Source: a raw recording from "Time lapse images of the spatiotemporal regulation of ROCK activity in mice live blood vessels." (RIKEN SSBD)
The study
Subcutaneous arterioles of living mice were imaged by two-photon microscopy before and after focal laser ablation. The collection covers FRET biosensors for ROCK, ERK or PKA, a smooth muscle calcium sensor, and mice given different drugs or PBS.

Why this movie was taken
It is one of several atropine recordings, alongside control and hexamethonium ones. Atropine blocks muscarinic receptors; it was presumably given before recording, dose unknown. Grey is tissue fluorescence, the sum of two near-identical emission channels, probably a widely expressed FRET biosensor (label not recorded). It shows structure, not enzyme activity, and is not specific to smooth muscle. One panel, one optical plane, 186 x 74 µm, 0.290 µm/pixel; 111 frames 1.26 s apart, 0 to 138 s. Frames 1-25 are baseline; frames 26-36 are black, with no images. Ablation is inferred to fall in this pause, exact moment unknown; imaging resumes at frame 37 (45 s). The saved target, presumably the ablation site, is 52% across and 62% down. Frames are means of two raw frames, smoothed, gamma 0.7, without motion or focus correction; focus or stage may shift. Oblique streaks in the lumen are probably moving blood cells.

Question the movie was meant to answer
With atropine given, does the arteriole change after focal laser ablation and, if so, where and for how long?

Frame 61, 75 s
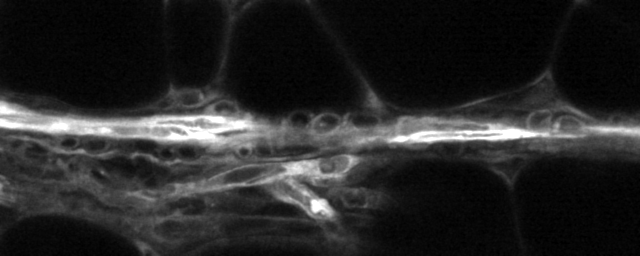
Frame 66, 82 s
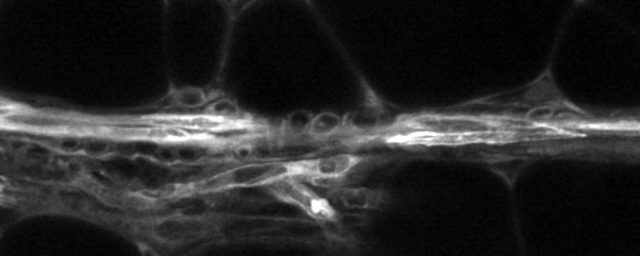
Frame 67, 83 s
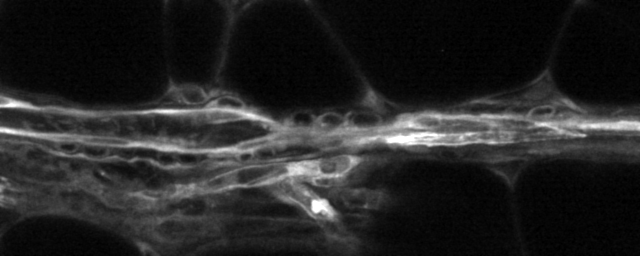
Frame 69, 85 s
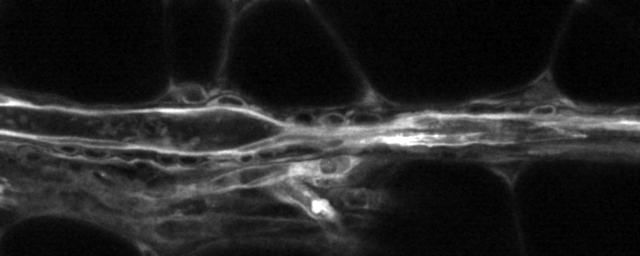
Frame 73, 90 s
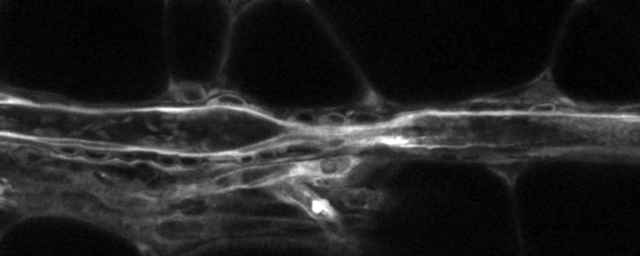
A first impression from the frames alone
The closed left segment snaps open within one frame interval, after slow creep. Seen: at 82 s the lining is a packed, folded band. At 83 s two smooth walls lie about 11-12 µm apart, and by 85 s about 13 µm. Adipocyte junctions stay put. A fold still hangs from the upper wall at 83 s and is gone by 85 s. The packed band had been creeping outward and separating into lines since about 60 s. Known: smooth muscle relaxation usually takes seconds or longer, and narrow vessels can show a critical opening pressure. Inference: force fell gradually until pressure exceeded the closing force plus any lining-to-lining adhesion, giving an all-or-none opening. If so, the 'duration' of closure measured by calibre is a threshold time, not the relaxation time of the muscle or of ROCK.

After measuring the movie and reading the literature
A clamped-shut arteriole reopens in about one second
After laser injury in one living mouse, a small artery squeezed shut for about half a minute loosened slowly and then regained about half its opening within one to two seconds, which would fit blood pressure suddenly beating the squeeze, although pressure was not measured and most other segments reopened more gradually.

What could not be tested comes first. No pressure, calcium, ROCK or volume signal accompanies this movie, so why the vessel opened is inferred. And none of the five other movies opened repeats the event in full; one shows a weaker version.

The event itself is real. After laser injury the arteriole closed on both sides of the lesion, its lining packed into a bright folded band. On the left, core brightness stayed near 200 for about 20 s, drifted to 180, then fell from 153 to 44 in a single frame, against scatter of about 3. Outer width jumped 5 um against a usual step of 0.16 um, and a 6.4 um lumen appeared. Fixed tissue beside the vessel held still and an adventitial line moved outward, so drift or focus is unlikely. Each frame averages two raw frames; that can blur a jump but not create one.

Two refinements matter. Frame 66, at 82 s, is already changing, so opening takes one to two frames. The slow creep beforehand is stronger at the left field edge; whether the snap itself sweeps from the left is only suggested, since the gradient weakens once creep is removed. And the snap is incomplete: it returns about half the lumen, and the rest follows with a time constant near 9 s. By eye, blood cells occupy the left part first and reach the tip some 10 s later.

Creep, jump and slow dilation fit the classic idea that a constricted small vessel is unstable near a critical pressure. A sudden end of muscle force fits less well but is not excluded. Nor can I tell falling local force from a block upstream giving way. Adhesion between folds is untested. That closure time is a threshold time and not a ROCK or muscle time is plausible for this segment and unproven.

The counts argue against generality. The right side of the same vessel opens over several frames. Atropine 4c has a one-frame jump on its left, but only 28% of the outer range, from a gap already open. Atropine 3c and 2a and the hexamethonium vessel open over three or more frames; the control is spoiled by focus shifts. Nothing here ties the snap to atropine.

The source paper was not found. The nearest paper opened (PMC12941644) credits the threshold principle to Burton in 1951. What is left as new is one timed, direct example in a living arteriole, with a caution for anyone timing spasms by calibre.

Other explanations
1. Upstream gate opening, version (b): about 30%, inside the 60%. For: creep and opening strongest at the field edge; blood cells on the left first. Against: 10-20 s of local creep beforehand, though rising pressure could cause that too.
2. Abrupt active muscle relaxation: about 20%. For: not measured, so not excluded. Against: wall keeps dilating slowly after the step; right segment gradual.
3. Lumen already open outside the plane, lining sliding or rotating into view: about 15%. For: one plane; band lines separate beforehand; in 4c a gap preceded the jump. Against: the outer width jumps 5 um and the adventitial line moves in the same frame.
4. Drift, focus, splice, averaging or display: about 5%. Fixed structures are steady. Each frame is the mean of two raw frames; that blurs a jump and cannot make one, but frame 66 may be a blend of a closed and an opening raw frame. Gamma 0.7 and near-saturated band pixels mean intensity percentages are not linear and early thinning may be hidden; the width measures depend less on this.
5. Adhesion of lining to lining: possible, untested.

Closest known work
Nearest opened: PMC12941644 (passages), a review citing Burton 1951 and Nichol 1951. Same: small muscular vessels are unstable below a critical pressure, collapse is a threshold event, and reopening needs pressure above it. Differs: whole-bed pressure-flow arguments in shock; the passages read show no image of one arteriole reopening. Left as new: the timed sequence of creep, jump and slow dilation in one living arteriole, n=1.
PMC13578819 (passages opened). Same: intravital two-photon imaging of a collapsed, wrinkled muscular tube opened passively by flow. Differs: vas deferens, opening progressive.
PMC9481242 and PMC11025166: seen only in search results, not opened. A search for abrupt arteriole reopening gave nothing on point.

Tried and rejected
Against my reading: 4c left is mostly gradual by intensity (largest step 20%); 3c middle takes 14 frames from 20 to 80%; main right is gradual; the left lead within the snap weakens once creep is removed.
Measurements dropped: outer-width tracking on the right segments (main R baseline 2.3 um and its largest step at 82->83 are tracking failures; 3c flips between two edges, so its 58->59 step is not real; 4c R is noisy). The adventitial line at x=60 and x=120 jumped between structures. The 1.75 px sideways shift of the upper nuclei box shows that box changed shape, so its 4.3 px is approximate. Control 2a is affected by focus shifts.
Unexplained: 4c right segment narrows from about frame 73 and shuts at 81-88 as the left opens, reopening at 88->89.
Not run: blood-cell tracking and the second control and hexamethonium movies (movie limit reached).

